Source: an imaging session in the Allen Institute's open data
# Serotonin axons in motor cortex are most active while a mouse licks for water that has not yet come

A water spout creeps toward a thirsty mouse. In the animal's motor cortex, the axons that supply serotonin brighten over the last two or three seconds of the approach and peak as the water appears. On average this looks like a signal of approaching reward.

This mouse happened to put that reading to a test. In the second half of the session it often stopped licking in advance, while the spout kept coming and kept paying. On those trials the serotonin ramp vanished. When early licking came back for a trial, so did the ramp. Yet licking as such was not the whole explanation, because most of the axons faded once water arrived, while the tongue was still working hard. What they followed best was licking that had not yet been rewarded.

All measurements here come from one 25-minute session in one mouse. Results from other work are cited, and guesses are marked as guesses.

## The system and the experiment

Serotonin reaches the cortex through thin, branching axons from the raphe nuclei of the brainstem. Many serotonin cell bodies in the dorsal raphe fire steadily while a mouse waits for sugar water and then burst when it comes (Li et al., 2016, Nature Communications). Recordings at the source cannot say which part of that message is delivered to a given patch of cortex.

Here the dorsal raphe serotonin neurons of a head-fixed, nine-month-old male carried a green calcium indicator targeted to their axons, and cortical neurons carried a red one. A two-photon microscope watched both, 19 times a second, in a half-millimetre square of primary motor cortex 174 µm deep, in layer 2/3. The field yielded 180 neurons active enough to detect and 21 small sites on serotonin axons. Several sites may belong to one parent cell. Axonal calcium reports activity in the fibre, and serotonin release itself was not measured.

The task was a brain-computer interface. After a tone, the fluorescence of one cortical cell, the conditioned neuron, drove a motorised spout toward the mouth. If the spout arrived within ten seconds, the next lick released water. The tongue could touch the spout before it arrived, but those licks earned nothing. I call them dry licks. Licks that fell short of the spout went unrecorded.

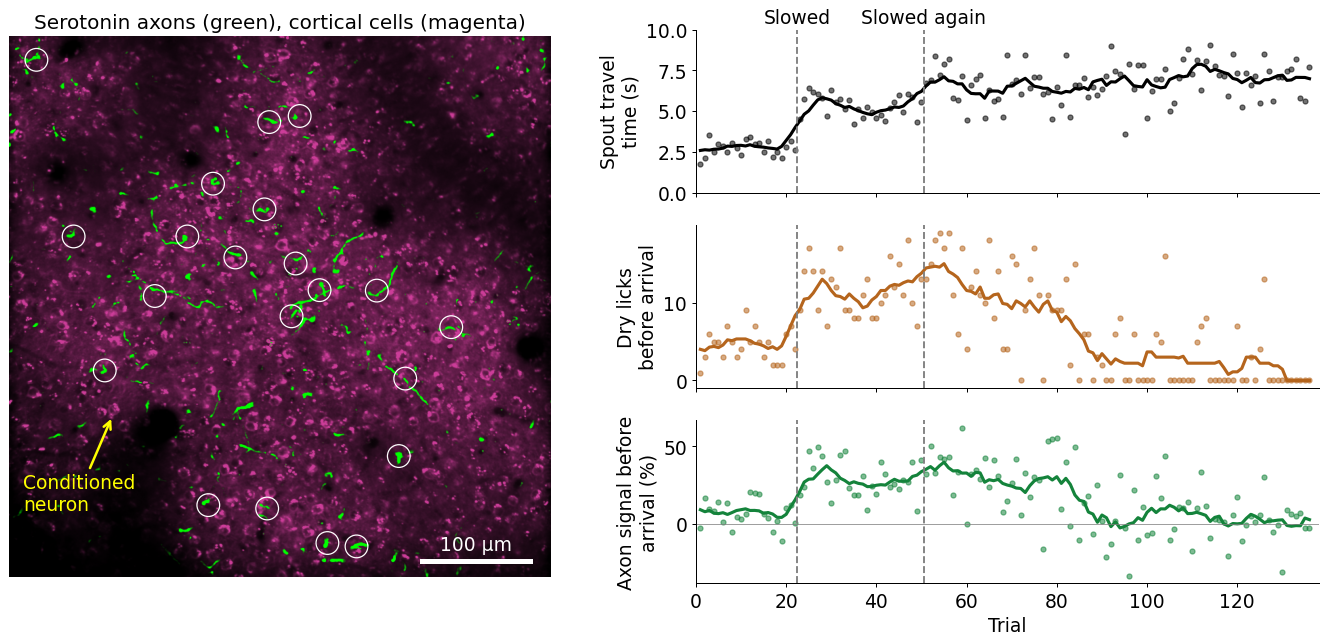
The picture shows the field, with the axon sites circled, and the graphs show the course of the session. The spout arrived in time on all 136 completed trials. It was made less sensitive to the neuron twice, at about trials 23 and 51, which lengthened its median journey from 2.8 to 5.4 and then 7.0 seconds. Dry licks rose from 4.5 per trial on the first 22 trials to 11.4 on trials 23 to 84, which I call the eager period. After about 13 minutes they dropped to 2.2 per trial, probably because the mouse was becoming sated. On the last trial it left the waiting spout untouched for 82 seconds.

## 1. The axons ignore the tone and switch on with the tongue

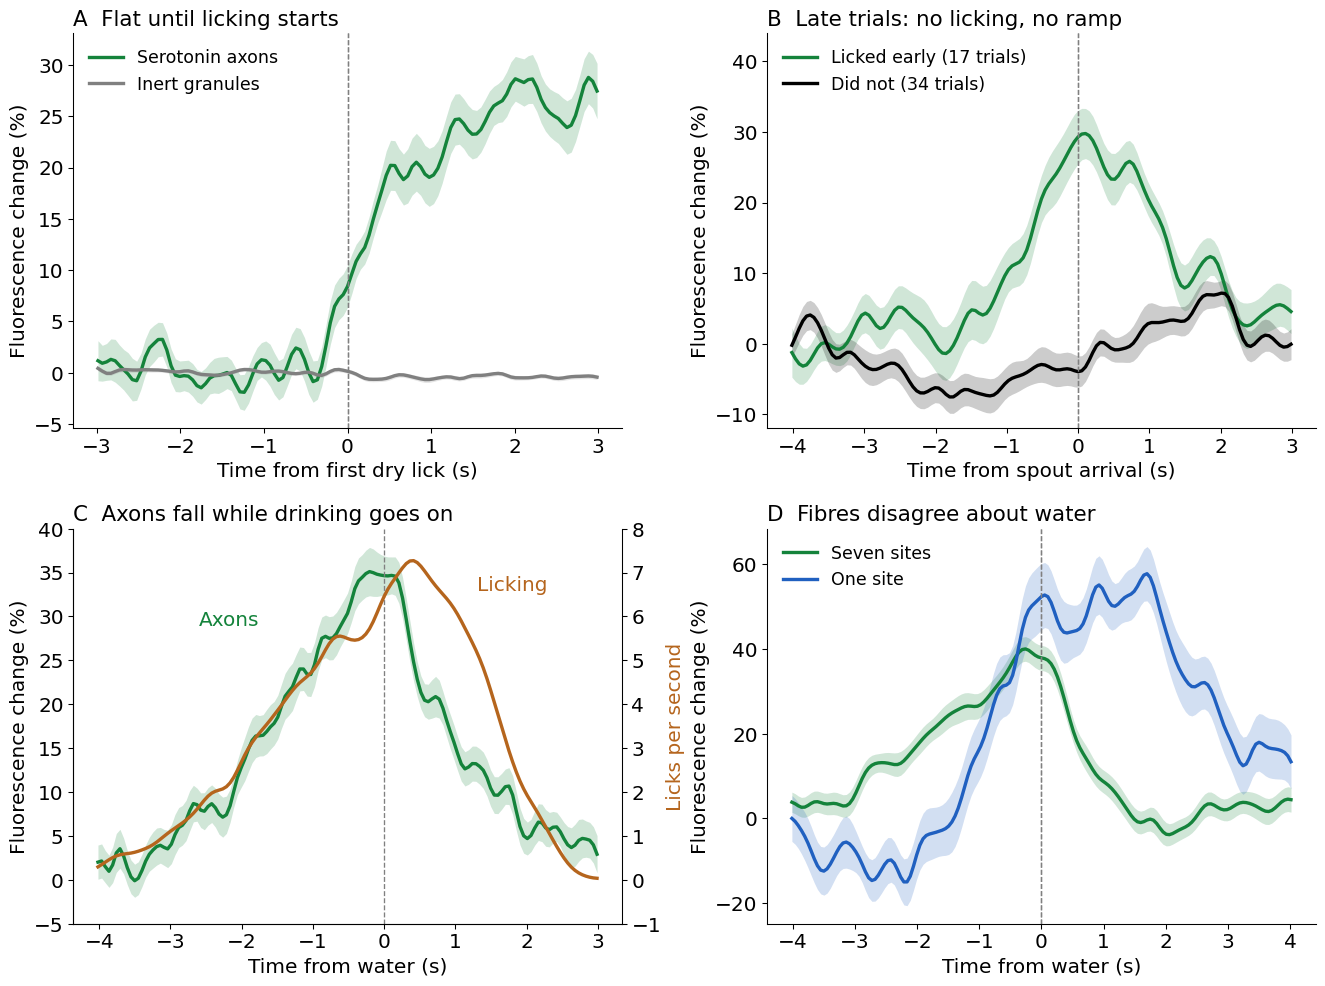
During the eager period the serotonin axons were 33% brighter around the moment of water than they had been early in the same trial, and they rose on 60 of the 62 trials. The other stretches of axon in the field, read together, rose by about 40%. Across the session, 15 of the 21 sites rose more than chance allows. Two seemed to fall, but only relative to a surround that brightened still more.

The tone produced no rise, and neither did the first half of the spout's journey. The first dry lick typically came 2.5 seconds before arrival, with the spout about 60% of the way in. Until just before that lick the axons sat at baseline (0 ± 1%, mean and standard error). They began to brighten about 0.2 seconds before the tongue touched, stood 18% above baseline over the following second, and kept climbing (panel A). The smooth ramp in an average aligned to water is therefore partly made of fairly abrupt onsets that occur at different times on different trials.

Licking moves the brain, and a thin axon can brighten merely by shifting into focus. Inert fluorescent granules in the same tissue provide a check. Single granules did change, some as much as axons, but in the eager period they dimmed as often as they brightened, and 622 of them together changed by less than 1%. Random sets of 21 granules almost never exceeded 10%. The brain also appeared to shift in depth most on the first 22 trials, when the axon response was only 12%. Discounting everything that varied with brain movement, which also removes real lick-related activity, still left 18 of the 33 percentage points.

The raphe may be driven along with the command to lick, without waiting for touch. That is a guess, and the slight lead over contact does not establish it: the tongue is already moving by then, and the lead disappears when brain movement is discounted.

## 2. The same approaching reward gives no ramp unless the mouse licks for it

Late in the session, trials with and without dry licks were intermixed. The spout took 7.0 seconds on average in both kinds, and both paid. In the last second before arrival, the axons stood 19 ± 3% above baseline on the 17 trials with dry licks. On the 34 without, they were at −4 ± 2% (panel B). About half of this difference remained with brain movement discounted. Fading of the indicator cannot explain a response that comes and goes between neighbouring trials.

The same rule held through the whole session. The signal before arrival averaged 7% on the fast opening trials, 30% in the eager period and 4% afterwards. Trial by trial it followed the number of dry licks with a rank correlation of 0.84. A correlation of 0.64 remained after allowing for time in the session and journey length. On held-out trials, the timing of dry and wet licks predicted 39% of the moment-to-moment variation in the axons. Spout position, tone, arrival and water together predicted 26%, and they added nothing once the licks were known.

These fibres therefore carried no automatic report that reward was near. This differs from the raphe as a whole in the freely moving mice of Li and colleagues, where activity rose during the wait even in animals that did not lick early. The axons that reach motor cortex may be a subset tied more closely to action. Alternatively, they may carry how much the mouse wants the water at that moment, with licking as the outward sign. On trials without dry licks the mouse typically took 1.2 seconds to collect its water, against 0.1 otherwise, so it was probably also less attentive. This session cannot separate wanting, arousal and action.

## 3. Water turns most of the signal down, though licking continues

If the axons simply followed the tongue, they would be brightest during drinking. Instead they levelled off around delivery and began to fall about 0.2 seconds after it, while licking was still speeding up (panel C). In the last second before water the mouse licked 5.1 times a second and the axons stood 31% above baseline. Between 0.5 and 1.5 seconds after water it licked 6.0 times a second, and they had fallen to 17%. The fall occurred on 54 of the 62 eager trials. A slow indicator would delay such a fall and could not bring it forward.

Over the session, a dry lick went with about four times as much axon signal as a wet one, with a plausible range of three to eight. Water did have some effect. On late trials with no dry licks, drinking lifted the axons from just below baseline to 7 ± 2% above it. The contrast was also weaker late in the session: nine late bouts of dry licking gave only 8% in their first second, though at half the lick rate of drinking.

One candidate mechanism is a drive to the raphe that builds while an action goes unrewarded and ends when it succeeds. Stimulating serotonin neurons makes mice persist in poking for water (Lottem et al., 2018, Nature Communications), although in another study it did not make them persist in pressing a lever (Taira et al., 2024, Frontiers in Neuroscience). A plainer possibility is that reaching for a distant spout is a different and harder movement than lapping from a near one. Reach length alone fits poorly, because the signal kept growing as the spout came closer.

## 4. Fibres in one patch of cortex disagree about the water

The pooled signal hides at least two time courses (panel D). Of the 11 best-measured sites, seven dropped sharply with water. Together they went from 34% above baseline in the second before it to 3% between 0.8 and 2 seconds after. Three fell less or not at all. One rose later than the rest and stayed bright throughout drinking. It went from 34% to 54%, although the size of that further rise depends on how the background glow is discounted.

These differences were stable: the sites' preferences on odd and even trials correlated at 0.84. The exceptional site kept its pattern when brain movement was discounted, and fewer than 1% of some 430 comparably well-measured granules rose as much after water.

Serotonin cell bodies are known to vary in their responses to reward (Cohen, Amoroso and Uchida, 2015, eLife). The likely explanation here is that different raphe neurons send branches into the same half-millimetre of cortex. If so, cortical cells a few hundred micrometres apart could receive serotonin at different moments, some mainly during the attempt and others also during its success. The second pattern rests on a single site, so its frequency is unknown.

## 5. Cortical neurons divide the trial into waiting, trying and drinking

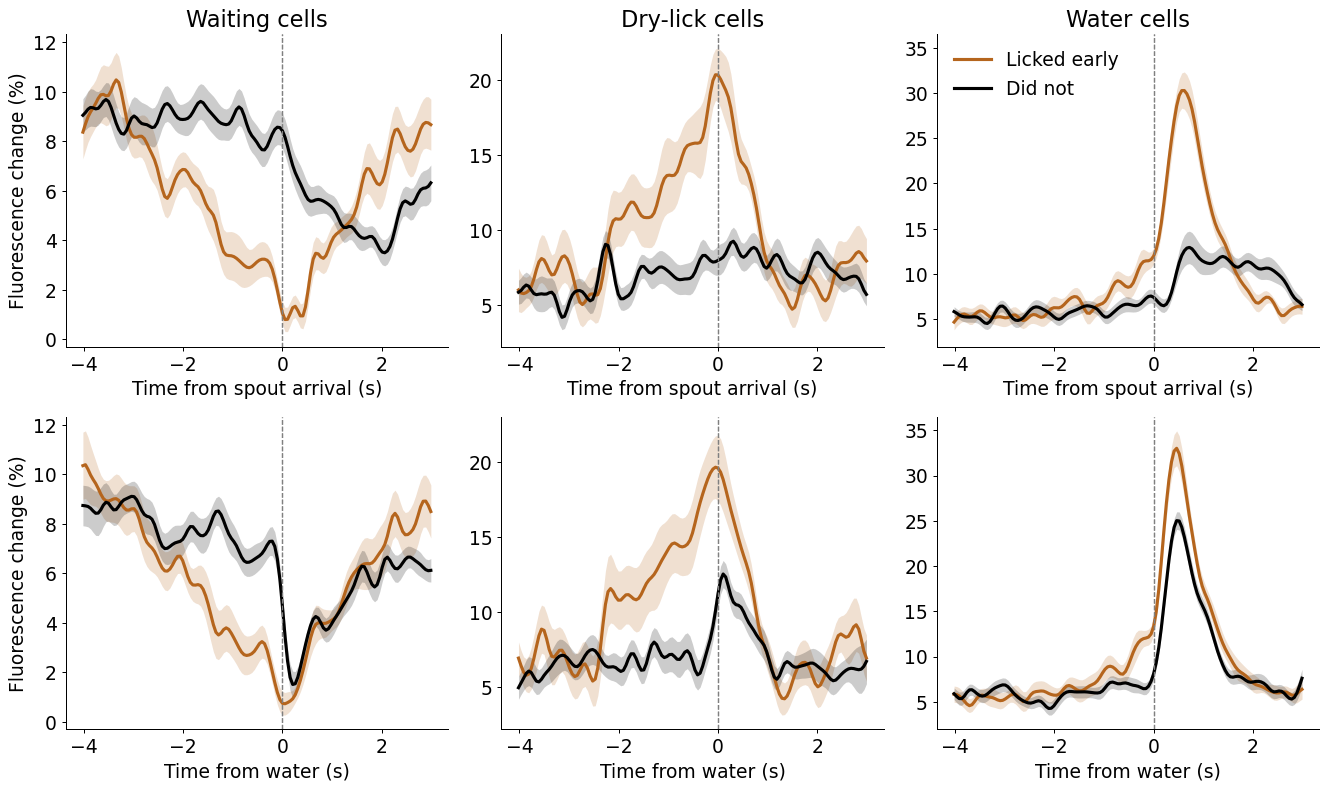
The fluorescence of 128 of the 180 cortical neurons (71%) followed the trial more reliably than chance. That overstates the neural share, because the brain moves in step with the trial and more than half of the inert granules passed the same test. About 60% of neurons passed with movement discounted. About 40% passed on their large calcium bursts alone, a test that under 5% of granules passed.

Among the 128, the largest group, 69 waiting cells, was most active between the tone and the first lick. Seventeen dry-lick cells peaked just before water, 35 water cells peaked after it, and seven peaked between trials. All these kinds remained under the stricter tests. Only 19 neurons brightened promptly at the tone. The groups are convenient divisions of a continuous sequence, and they were largely intermingled, with cells of one kind only about 5% closer together than chance.

The late trials test these labels. The figure shows cells classed from the first 84 trials and then watched afterwards. Waiting cells produced 2.3 large calcium bursts per minute while the mouse waited and 0.25 during dry licking. When the mouse did not lick, they stayed active right up to the spout's arrival, so their activity ended with the start of licking and not at a fixed point in the approach. Dry-lick cells burst 6.2 times a minute during dry licking and 1.3 during drinking. Like the serotonin axons, they lost their ramp when the mouse did not lick early. Water cells were the mirror image, at 1.3 and 7.5.

Water cells peaked about half a second after delivery and adapted little. Their response was 23% on trials 23 to 50 and 21% near the end, although licks in the first two seconds of drinking had fallen from 12 to 7. My guess is that they report the feel of water or the movements of swallowing it more than its worth.

A few cells were enough to read out these states, though part of what they reported may be brain movement. On held-out trials the ten most informative neurons told whether the mouse was licking in a given half second with 85% accuracy, where chance is 50% and all 180 gave 87%. Ten random neurons gave 66%, and it took about a hundred to match the best ten. Brain movement alone gave 80%, however, and discounting it lowered the neurons to 65%. Three well-chosen neurons told dry from wet licking with 88% accuracy. Here too movement alone did well, at 77 to 87% depending on how fully it was described, but the population still reached 74 to 85% with movement discounted.

## 6. Serotonin axons rise as the waiting cells fall, but need not be what silences them

The serotonin axons and the waiting cells moved in opposition, with a correlation of −0.50. The axons moved together with the dry-lick cells (0.38) and the water cells (0.49). It is tempting to conclude that serotonin switches the cortex from waiting to acting.

The evidence for that is weak. Once licking, task events and brain movement were accounted for, the three correlations shrank to −0.14, 0.13 and 0.16. These remainders exceed chance, but unmeasured differences in the vigour of licking could produce them. Moreover, waiting cells shut down just as completely during drinking on late trials without dry licks, when the serotonin response was small.

The simplest account is that a shared command starts licking, recruits the raphe and reorganises the cortex, with local inhibition probably quieting the waiting cells. Serotonin would then reach a circuit that is already changing state, and might adjust its gain or plasticity.

## 7. The conditioned neuron burst more once the spout slowed, although the reward never required it

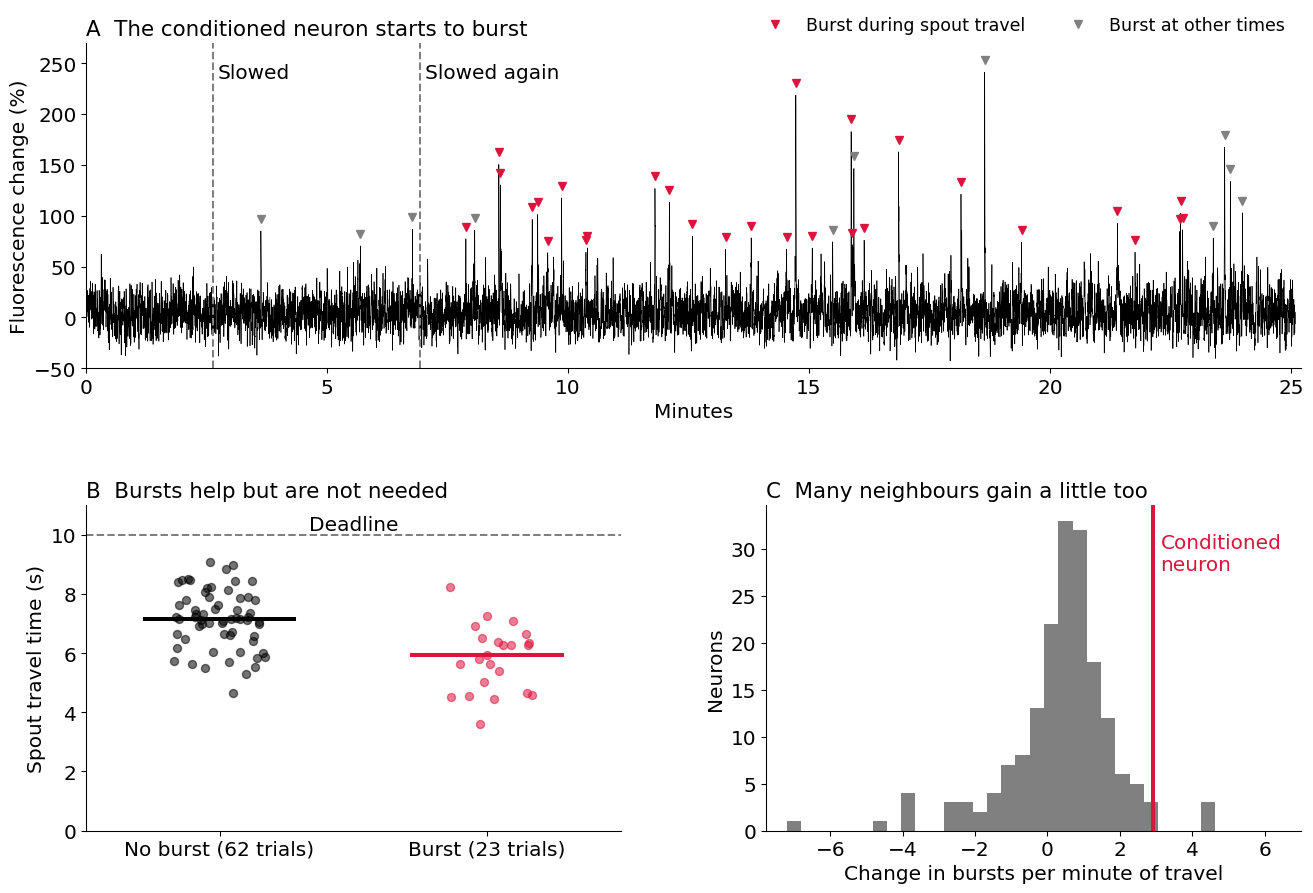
The perfect success rate says little about learning. The threshold for moving the spout lay within the conditioned neuron's resting fluorescence, which exceeded it 62% of the time. Even at the hardest setting, the cell's burst-free signal from outside the journeys would have brought the spout in on time in an estimated 98% of attempts.

The neuron changed nonetheless. It produced no large burst during any of the first 50 journeys. From trial 56, about a minute after the second slowing, it produced 28, a rate of 2.9 per minute of travel at the hardest setting. Its rate in the rest of the trial cycle stayed low, at 0.9 per minute before and 0.6 after. Its resting brightness did not rise, so it had not simply drifted into focus. Of the 28 bursts, 26 came before the first lick. Since they drove the spout, journeys with a burst took a median of 5.9 seconds, against 7.2 without.

Only three of the other 179 neurons gained more bursts. This resembles the sparse, rapid increase in the conditioned neuron reported for this task ("Functional reorganization of motor cortex connectivity during learning", bioRxiv preprint, 2026), which that study links to changes in local connections.

Several facts argue for caution. In all, 128 neurons gained some bursts, and the median change across the field was half a burst per minute. Journeys did not get shorter over the final 86 trials. The neuron burst four more times while the mouse ignored the last spout, and 2.5 times a minute in a separate recording without the task. That recording probably came first, since the field in it resembles the start of the session more than the end. If so, the cell was returning to about its resting rate, and longer, quieter waits may simply have released activity that it already had.

The serotonin axons did not mark these useful bursts. In the second after one, they changed by 1.6 ± 2.5%. If serotonin helps this circuit to learn, it does not appear to do so by flagging the successful burst as it happens. It comes seconds later, when the mouse starts to lick.

## What this adds up to

In this mouse, layer 2/3 of motor cortex passed through three states on an eager trial: waiting, licking without reward, and drinking. Most of the measured serotonin input belonged to the middle state. It grew when a slower spout drew out more fruitless licking, and it largely disappeared when the mouse stopped trying early.

My guess is that these fibres tell motor cortex that an action is under way and has not yet paid off. Withholding water on occasional trials, with the spout fully in reach, would test that. A signal of unrewarded effort should stay high for as long as the mouse keeps licking, whereas a signal tied to reaching should fall.

